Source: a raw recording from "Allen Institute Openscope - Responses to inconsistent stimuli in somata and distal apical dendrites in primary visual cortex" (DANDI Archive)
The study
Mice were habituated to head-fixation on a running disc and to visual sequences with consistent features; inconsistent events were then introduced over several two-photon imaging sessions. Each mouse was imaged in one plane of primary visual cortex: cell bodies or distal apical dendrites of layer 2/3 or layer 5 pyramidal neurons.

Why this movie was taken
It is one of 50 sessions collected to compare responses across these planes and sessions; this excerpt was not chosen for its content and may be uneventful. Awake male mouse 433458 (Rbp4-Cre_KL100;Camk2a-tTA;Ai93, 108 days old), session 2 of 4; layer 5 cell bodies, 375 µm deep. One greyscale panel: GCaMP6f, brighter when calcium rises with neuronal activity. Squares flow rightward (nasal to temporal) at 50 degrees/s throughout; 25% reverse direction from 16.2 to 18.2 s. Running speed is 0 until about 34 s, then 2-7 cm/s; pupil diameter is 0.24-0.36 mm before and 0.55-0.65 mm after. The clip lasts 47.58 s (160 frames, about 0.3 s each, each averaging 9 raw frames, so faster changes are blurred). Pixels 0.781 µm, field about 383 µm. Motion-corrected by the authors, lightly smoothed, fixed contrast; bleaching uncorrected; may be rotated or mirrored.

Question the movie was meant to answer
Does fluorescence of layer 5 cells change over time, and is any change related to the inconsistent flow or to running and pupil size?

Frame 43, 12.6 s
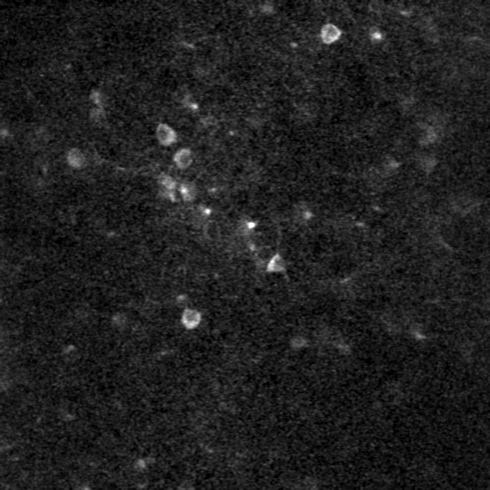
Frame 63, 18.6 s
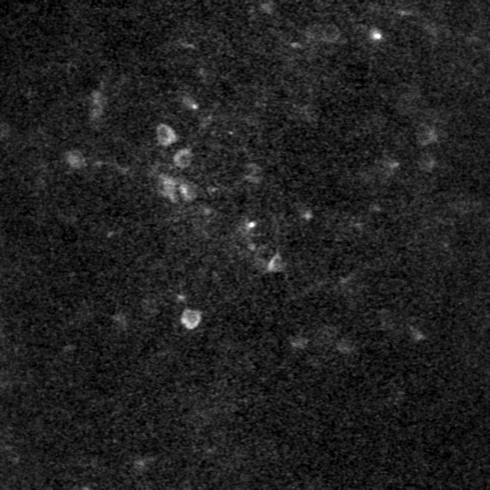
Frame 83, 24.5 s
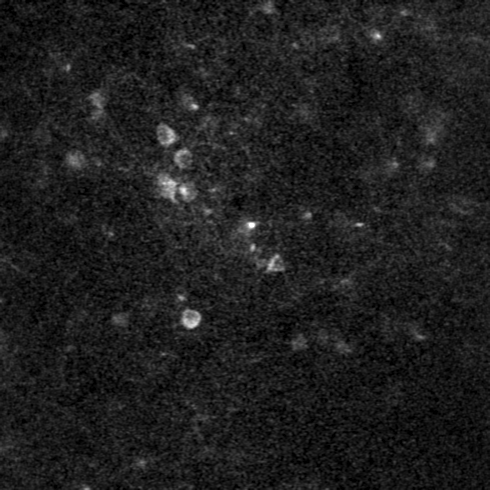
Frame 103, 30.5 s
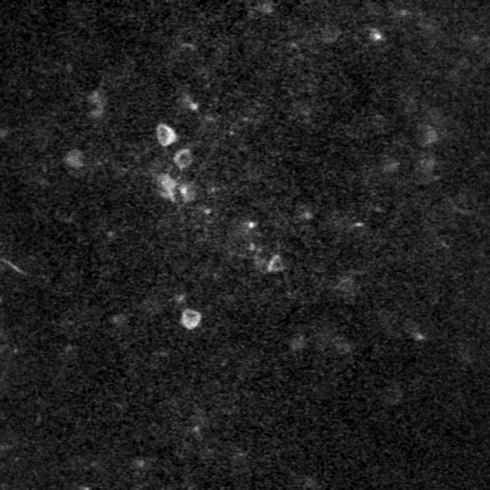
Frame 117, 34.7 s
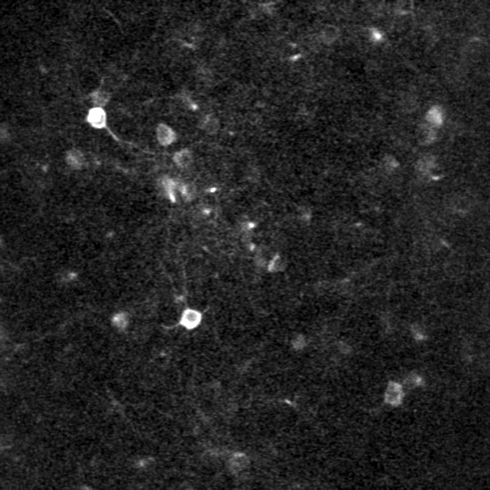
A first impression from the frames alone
A distant soma and a compact spot brighten together repeatedly, both still and running. Seen: the two brighten together at 12.0-12.6, 25.7, 33.5-33.8, 40.7 and 41.9 s, and probably near 38.3 s. They are dim together at 13.5 s and at about 34.7 s. The match is imperfect: the soma fires at 8.1 s with the spot weak, and the spot is bright at 1.2 and 39.2 s without the soma. The notes list these events separately and never pair them. Established: layer 5 apical trunks cross this depth and can appear as compact spots. Inference: the spot may be the trunk of a deeper cell that shares input with the far soma. Less likely, it is a process of the same cell. A pair that keeps its link across arousal states would be more informative than a general rise during running.

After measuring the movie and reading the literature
Two distant brain sites briefly light up together
In a 48-second clip of mouse visual cortex, a cell body and a small bright spot about 170 µm away lit up together six times but also nine times separately, and in a clip from three days later they never lit up together, so this looks like ordinary partial co-firing, probably of two neurons.

The two decisive tests, a session-long correlation and a depth stack, cannot be run on one-plane clips of 48 s. The one replication available, the same field three days later, came out against a fixed link.

The first reader nevertheless saw correctly. A ringed layer 5 soma near the upper edge and a compact spot about 169 µm away brighten together at 12.3, 25.7, 33.5, 38.3, 40.7 and 41.9 s: 6 of 11 soma events and 6 of 10 spot events. Correlation is 0.64 over the clip, 0.56 still and 0.74 running, above every circular shift, and hardly changes with neuropil factor or ROI size. Residual shifts are at most half a pixel. Removing population activity, run state and global brightness leaves r at 0.68.

The claim of a link kept across states is much weaker. Only two joint events occur while still; without them that correlation falls to 0.29. Event matching gives p = 0.019 overall but does not reach 0.05 in either state alone. Sixty of 2,611 other pairs match or exceed the whole-clip correlation. The pair was chosen by eye; a blind scan of 2,375 pairs over 100 µm apart ranks it first for consistency across states, and comparable pairs occur in both other movies opened, depending on threshold and split. The excerpt alone could make an occasional pairing look like a rule, and 0.3-s averaging hides finer timing.

The two sites are probably different neurons. The soma has a large event at 8.1 s while the spot is quiet, and the spot fires at 1.5, 36.2, 39.2 and 43.1 s without the soma. A dim halo beside the spot follows the spot (r 0.82-0.87) rather than the soma (0.52-0.54) and brightens at 39.2 s but not at 8.1 s, as an out-of-focus body of a second cell would, although leaked light may contribute. Within a single V1 layer 5 cell, published soma-trunk coupling is high and unaffected by locomotion. That the spot is a trunk, and why the cells fire together, is untested.

In session 3 both sites are found after a 6.7-pixel shift and both are active, yet 0 of 4 soma events and 0 of 2 spot events match; r is 0.01 or 0.05. Chance of this if the session-2 match rates held is 0.04 and 0.16. Flow runs the other way and the soma is seen as a crescent, so a stimulus-dependent link remains possible.

The source paper describes distributions of pairwise ROI correlations for these recordings. Pair correlations not explained by arousal, and ensembles seen in one session only, are in print. The observation is real, ordinary, and too short to support more.

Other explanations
1. Selection of the best pair among thousands (about 12% as the whole explanation; certainly a contributor). For: an unbiased scan of 2,375 pairs over 100 µm apart ranks this pair first for consistency across states, as a hand-picked pair would be; similar pairs occur in other movies; 60 of 2,611 pairs match or beat its whole-clip r. Against: it exceeds every shift.
2. Same cell, soma and its own process (about 3%). For: zero lag. Against: 9 unmatched events, the halo that follows the spot, no visible path, session 3. Published within-cell soma-trunk coupling is high, still or running (PMC6974354).
3. Common arousal or running drive (about 5% for the pairing as a whole; a likely contributor after 33.5 s). For: a median of 13 sites above threshold while running against 1 while still. Against: joint events at 12.3 and 25.7 s while still, partial r 0.66-0.68.
4. Depth or frame motion, neuropil, display or processing artefact (about 2%). Against: shifts at most 0.5 px and stable ring shape; result unchanged at any neuropil factor. Averaging 9 raw frames into 0.3 s can make events up to about 0.3 s apart look simultaneous, so millisecond synchrony is not shown; it cannot create two separate rises. The 48-s excerpt could by itself make an occasional pairing look like a rule.
5. Inconsistent flow. Not a cause of the joint peaks: none of 6 falls between 16.2 and 18.2 s.

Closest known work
Nearest opened: PMC13012721 (passages read): pairwise noise correlations in V1 and higher areas are reproducible, decline only weakly with distance, and are not explained by arousal state. Same idea of a pair link beyond arousal; differs in being quiet wakefulness and a population study. Left as new: only this one example, which spans still and running on six events.
PMC8376248 (passages read): coactive layer 2/3 ensembles in V1, some lasting weeks and some seen in only one session. Same kind, including the one-session case; differs in layer and in 5-minute recordings.
PMC6974354 (passages read): soma, trunk and tuft of single V1 layer 5 cells are highly coupled, still or running. Differs because that is one cell, and these sites fire independently.
PMC10192216 (passages read): pairwise ROI correlation distributions in this very dataset.
PMC4725109 (abstract in search only): factors that set pairwise correlations in cat V1.

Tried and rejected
Same-cell reading: rejected on unmatched events, the halo and session 3. Motion and duplicated frames: rejected. Neuropil factor, ROI size and still/run boundary: varied without changing the result. Global brightness or running as sole cause: rejected by partial correlation. A wider shared ensemble: sites near (250,10), (469,358), (65,64) and (451,219) correlate with both sites, but mainly while running and not at frames 42 and 87. Poor ROI on the crescent-shaped soma in session 3: rejected with a fitted ROI. Checks failed part way; the full statistics come from a check. Not runnable: session-long traces, depth stack, sub-0.3-s timing.

